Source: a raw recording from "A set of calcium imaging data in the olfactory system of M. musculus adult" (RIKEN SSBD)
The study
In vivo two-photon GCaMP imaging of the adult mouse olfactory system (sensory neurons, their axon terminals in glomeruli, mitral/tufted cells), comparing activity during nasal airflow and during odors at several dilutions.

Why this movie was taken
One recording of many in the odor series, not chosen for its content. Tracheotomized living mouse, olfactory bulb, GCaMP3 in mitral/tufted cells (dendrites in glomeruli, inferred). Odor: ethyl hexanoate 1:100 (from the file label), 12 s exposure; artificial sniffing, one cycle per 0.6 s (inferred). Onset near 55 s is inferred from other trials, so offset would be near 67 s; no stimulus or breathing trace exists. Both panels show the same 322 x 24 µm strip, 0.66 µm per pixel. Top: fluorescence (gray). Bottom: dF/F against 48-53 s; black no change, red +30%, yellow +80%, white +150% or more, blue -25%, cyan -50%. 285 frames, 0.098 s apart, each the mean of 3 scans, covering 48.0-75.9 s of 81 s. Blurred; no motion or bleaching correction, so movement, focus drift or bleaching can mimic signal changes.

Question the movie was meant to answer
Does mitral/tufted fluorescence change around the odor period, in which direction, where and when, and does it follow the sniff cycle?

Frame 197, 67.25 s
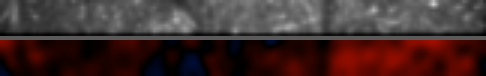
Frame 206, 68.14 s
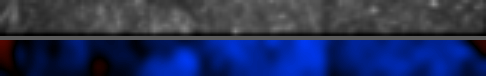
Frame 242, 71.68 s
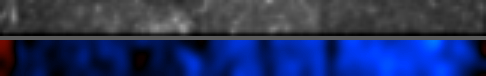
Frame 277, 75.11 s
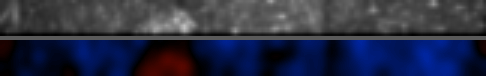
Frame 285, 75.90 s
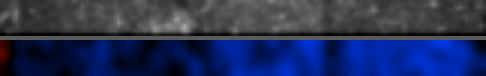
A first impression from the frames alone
Post-odor dimming weakens the airflow pulse in two glomeruli but largely spares the wedge. Seen: from about 67.45 s the central and far domains sink to about 16-22% below baseline. By the notes' measurements their sniff pulse shrinks to 4-5 percentage points, less than half its pre-odor size, while the wedge keeps about 10 of 13 points. The far domain is darkest although the central one responded more strongly to odor. Bleaching or uniform dimming would scale every domain and would not shrink a pulse selectively. Inference: adapted receptors or lasting glomerular inhibition may reduce the response to airflow itself, so recent odor would reset mechanosensory drive one glomerulus at a time. Focus loss is a real competitor.

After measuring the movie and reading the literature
After a smell, airflow signals weaken in responding patches
In 4 of 4 recordings of one spot in a mouse's smell centre, for at least eight seconds after an odor the small signal locked to each puff of nasal air fell to about 40-70% in two patches that had responded strongly to the odor, while a third, weakly odor-responsive patch kept about 80%, but no odor-free control shows that the odor caused it.

No blank-air trial, sensory-axon movie or reference fluorophore was available, so whether odor causes this loss, and where, is untested. What can be counted is one field, three usable domains and four trials.

Each artificial sniff brightens patches of mitral/tufted dendrites. After the 12 s odor the beat, divided by mean fluorescence, falls to 0.43-0.63 in the central patch and 0.50-0.66 in the far patch in 4 of 4 trials; the wedge keeps 0.79-0.86. Wedge and far differ significantly in 4 of 4, wedge and central in 3 of 4. Moving or dividing the regions hardly changes this. The 0.6 s rhythm continues.

A sham split inside the pre-odor period gives 0.80-1.20. Central and far lie below all of these even against only the last pre-odor half (0.44-0.64, 8 of 8). The wedge (0.79-0.91) sits at the edge of drift, so its own loss may not be an odor effect. In the main movie all pulses had already fallen to 0.80-0.83 before odor, so that movie overstates the loss.

Scan averaging and blur act equally before and after and cannot create the change, though blur mixes neighbours. Bleaching scales pulse and mean alike. Defocus is less secure: lateral shift is 0.7-1.3 um and structure correlates at 0.94-0.97, but fine contrast falls more than mean. Constant background plus indicator nonlinearity could make pulse and remaining signal shrink together, although one line does not hold during odor.

My reading is reduced sniff-driven excitation in two strongly odor-driven domains. Loss of mean and beat coincide across the strip (r=0.86-0.96), as if much dimming were missing sniff transients; central decays faster than that needs. Against a general rule, the left domain responds to odor by up to 32% without a dip, and the seam loses pulse too. 'One glomerulus at a time' and 'mechanosensory' are not shown.

The nearest opened paper, PMC4585128, shows habituation of later odor responses after 30 s odor, with nerve stimulation spared; PMC8474650 adds a bulb component. Left as new is only that the test stimulus is the sniff without added odor, unequally affected. The probable source, Iwata et al. 2017, could not be read and may plot these trials. I rate it a repeatable observation and a new case of known habituation, of moderate interest until blank trials exist.

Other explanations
1. Indicator nonlinearity or constant background: 0.2 as full account, more as contributor. For: a background of 66-88% of baseline makes pulse proportional to the remaining signal before and after odor. Against: one fixed line does not cover odor: within odor, pulse versus mean is nearly flat (central slope 0.04-0.15) or negative (far -0.05 to -0.16), and extrapolates to 25-37 points where 5-14 are seen; wedge prediction fails in FOV2_4 (33.5 vs 18.0). It cannot explain why domains lose mean unequally.
2. Axial focus or tissue shift: 0.15. For: 0.7-1.3 um lateral shift; fine contrast falls more than mean in central and far. Against: shift-tolerant ROIs give the same ratios, structure correlates 0.94-0.97 in those domains, dimming follows domain borders in 4 of 4. Depth is unmeasurable, and loss of active fine structures would look alike.
3. Less airflow when the valve closes: 0.15 as contributor. For: wedge also falls; no flow trace. Against: a uniform drop does not give unequal losses unless domains differ in flow threshold.
4. Slow drift unrelated to odor: 0.1. For: main pulses fell to 0.80-0.83 before odor in all domains. Against: across trials the sham is 0.80-1.20 and central and far post values stay at 0.44-0.64 of the last pre-odor half.
5. Bleaching: below 0.03; it scales pulse and mean alike, and the mean partly recovers in central in 4 of 4.
Overlaps allowed; figures are not exclusive.

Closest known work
Nearest, opened: PMC4585128. M/T and juxtaglomerular GCaMP2; 30 s odor lowers later odor responses to 70% at 1 min, recovers by 6 min, cross-habituates; nerve stimulation spared. Same: odor history lowers glomerular responses. What is left as new: the test stimulus here is the sniff cycle without added odor, seconds after odor offset, with domain-unequal loss. That remainder is small and its odor cause untested.
PMC8474650 (opened): output adapts more than input over repeated 3 s odors; most output glomeruli return to baseline after odor, some show complex off dynamics. Not sniff pulses in passages read.
PMC5719977 (opened): mitral GCaMP3 adapts to continuous odor to about 50%; tests odors on background.
PMC3610170 (opened): M/T GCaMP2 as summed sniff transients with habituating amplitude; supports the summation reading.
PMC7378796 (opened): baseline sniff-locking; no odor history in passages read.
PMC13116878 (opened): glomerulus-specific, partly airflow-driven basal activity.
PMC4672005 (opened): M/T intensity adaptation.
Not open: PMC3761593 (odor afterimage), PMC4299258 (receptors underlie mechanosensitivity); either may be closer.

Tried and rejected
Left domain as pulse control: rejected, pre-odor pulse only 2-4 points, ratios scatter 0.24-1.37. Seam-subtracted ratios: far unusable because the remainder is near zero (0.57-2.17); central minus seam 0.18-0.59, wedge minus left 0.95-1.09, noisy. Block correlation of odor response with pulse loss (-0.63 to -0.72): not used as proof, blocks are not independent. My earlier statement that a constant background roughly predicts odor-period pulses is withdrawn: the direct test within odor failed. First registration script failed, replaced. No Hill-type GCaMP fit: true background unknown.

Raw-data handling: averaging three scans (0.098 s) and spatial smoothing lower pulse size alike before and after, so cannot create a time change; the 4-um blur mixes neighbours and probably explains part of the seam's pulse and understates domain differences. The detector offset left in dF/F shrinks all dF/F and makes the normalised ratio sensitive to background (rival 1). The dF/F baseline (48-53 s) lies in the pre-odor window and main pulses drift within it. The excerpt ends at 75.9 s, so full recovery is unseen.

